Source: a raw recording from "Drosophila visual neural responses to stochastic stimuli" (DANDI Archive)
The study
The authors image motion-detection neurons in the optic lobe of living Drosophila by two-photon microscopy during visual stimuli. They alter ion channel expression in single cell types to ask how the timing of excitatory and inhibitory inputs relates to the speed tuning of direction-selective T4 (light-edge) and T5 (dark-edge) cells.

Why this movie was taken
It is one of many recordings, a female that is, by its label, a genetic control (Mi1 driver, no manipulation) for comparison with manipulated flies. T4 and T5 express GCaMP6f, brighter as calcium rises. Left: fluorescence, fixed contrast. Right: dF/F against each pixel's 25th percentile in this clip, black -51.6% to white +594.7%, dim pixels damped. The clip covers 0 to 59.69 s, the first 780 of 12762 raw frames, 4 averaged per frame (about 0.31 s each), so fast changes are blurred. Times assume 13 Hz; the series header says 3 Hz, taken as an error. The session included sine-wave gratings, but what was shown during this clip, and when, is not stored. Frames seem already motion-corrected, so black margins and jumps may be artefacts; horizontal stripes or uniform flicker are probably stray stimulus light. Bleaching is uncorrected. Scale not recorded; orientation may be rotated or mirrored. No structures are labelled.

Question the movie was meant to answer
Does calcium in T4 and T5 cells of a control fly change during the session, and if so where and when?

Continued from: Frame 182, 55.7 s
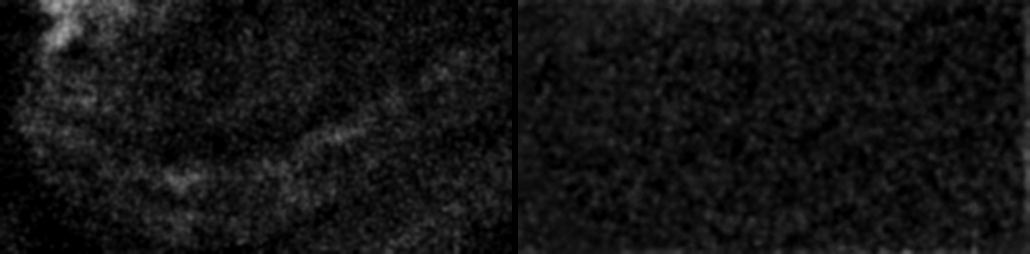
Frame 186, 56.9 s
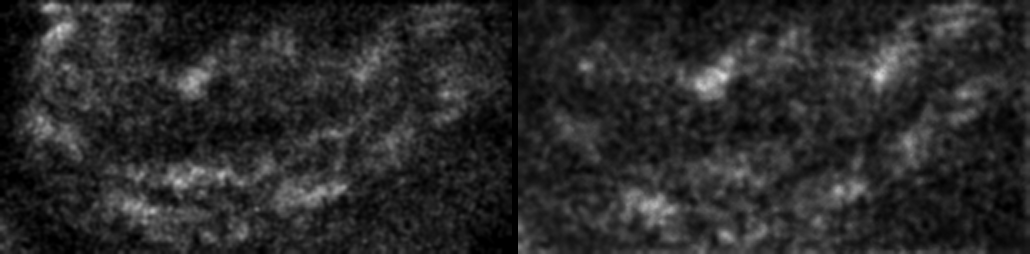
T4 and T5 neurons leave rest for a fifth response episode, as expected if visual drive resumes and reaches many retinotopic positions or layers at once. GCaMP6f dF/F rises faintly from about 56.3 s, then clearly by 56.6 and 56.9 s. The background lifts with it, so this is probably another light edge acting mainly through T4. The two earlier brightening episodes began near 7.4 and 32.0 s, so they recur about every 24.5 s.

By 56.9 s calcium is up in the inner patch, the strand beside the band toward the far end, and several outer and mid-band arbors, while neuropil between them changes less. At 56.6 s the pattern resembles the start at 32.9 s about as well as that at 7.7 s, but by 56.9 s it matches the first episode, at 8.0 s, more closely. The strand's peak starts nearer the far end and lies closer to mid-band by 56.9 s, but the inner patch brightens in place and outer activity spreads toward the far end. Layers with different direction preferences could account for that mixture under one edge.

Both strands of the main band sharpen in raw fluorescence while arbors around the bend change shape, so a focus shift may contribute, although the rise builds over successive frames.

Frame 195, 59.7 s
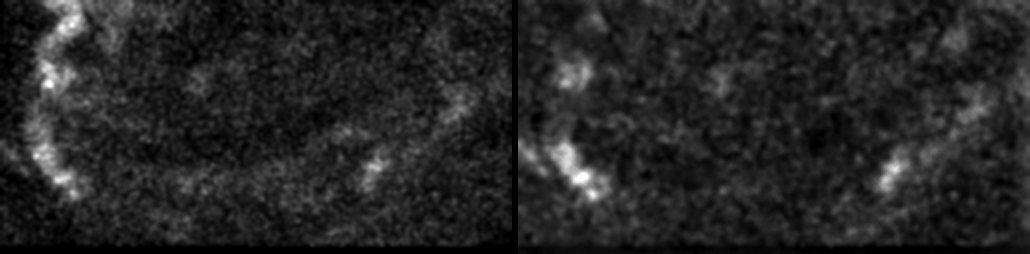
T4 and T5 neurons let most of this response fade in place, then a new set of arbors responds abruptly, as expected if drive leaves some positions or layers and reaches others. The inner patch is strongest until 57.8 s and fades gradually after that. The strand beside the band is weak by 57.8 s, and mid-band and outer arbors follow. A compact cluster between mid-band and the far end instead strengthens in place from 57.5 to 59.7 s, so it receives sustained or growing drive rather than slowly losing old calcium.

From 59.4 s the end that lit at 11.1 s rises, and by 59.7 s parts of it reach the dF/F ceiling, with strong raw fluorescence extending around the bend. A frame shift may exaggerate this. The sites, their order and the roughly 3 s delay closely match the first episode about 49 s earlier, so the stimulus sequence has probably started again and the cells respond much as before. The background remains raised, as it did then. The clip ends before any sweep appears. Overall, this control fly's T4/T5 calcium changes in discrete, spatially ordered episodes separated by quiet under both steady light and steady dark.

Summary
T4 and T5 neurons compare excitation and inhibition that arrive with different timing from neighbouring points in the eye. From other work, T4 prefers moving light edges and T5 dark edges, and their lobula plate terminals are layered by preferred direction [PMC5582866]. Here their GCaMP6f-labelled arbors began near resting calcium, then responded in five episodes starting near 7, 21, 32, 45 and 56 s.

Each complete episode included a calcium wave. Waves crossed the curved band one way at 11.1-12.6 and 23.1-25.2 s, then the opposite way at 33.2-35.4 and 45.2-47.7 s. Arbors behind the peak usually emptied within about a second, as expected if moving edges drove successive retinotopic columns. A uniform background rose in the first, third and fifth episodes and fell in the second and fourth, probably stray light from the screen. The likely order is a light then a dark edge one way, a light then a dark edge the other way, and then a repeat; the fifth episode closely matched the first, 49 s earlier. T4 therefore probably dominated the odd episodes and T5 the even ones. The cells were quiet both with the screen bright (16.0-20.0 and 39.4-44.9 s) and dark (26.8-31.7 and 53.5-55.7 s).

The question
Yes for whether, where and approximately when calcium changes; only indirectly for why. The band reaches the scale's ceiling at 11.1, 34.2 and 46.2 s, and no arbor stands out in the quiet periods. The uniform offset of about 30 percentage points in the bright ones should not be read as calcium. Tissue shifts could add to single jumps but hardly explain ordered waves that recur, and other control flies show the same light changes and, in several, waves in the same order at similar times.

The clip covers only the first minute. The stimulus is inferred, not logged, and T4 cannot be separated from T5 by anatomy. It cannot show speed tuning or the effect of a manipulation.

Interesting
First, both forward waves run along the outer side of the band and both backward waves along an adjoining inner strand, whichever way the light changes. This is what two neighbouring lobula plate layers with opposite preferred directions, each shared by T4 and T5, would produce. Confidence is moderate to high, although the outer arbors also respond at the start of some episodes. Logged edges in all directions, with layers labelled, would decide it.

Second, the inner patch often shifts with the band (12.0-12.6, 23.7-24.3 and 45.2-46.5 s), perhaps because both map the same visual space in different neuropils or layers. Confidence is moderate, as the pairing breaks at 33.5 s. Small spots flashed at known positions, with volumetric imaging, would test it.

Third, some clusters stay bright in place while activity moves elsewhere (21.5-24.9, 35.7-37.8, 46.8-50.2 and 57.5-59.7 s), longer than GCaMP6f usually decays. Sustained local drive is possible, but so is a focus change; confidence is low, though the last of these follows a similar one in the first episode. A calcium-insensitive reference fluorophore and faster imaging would separate these.

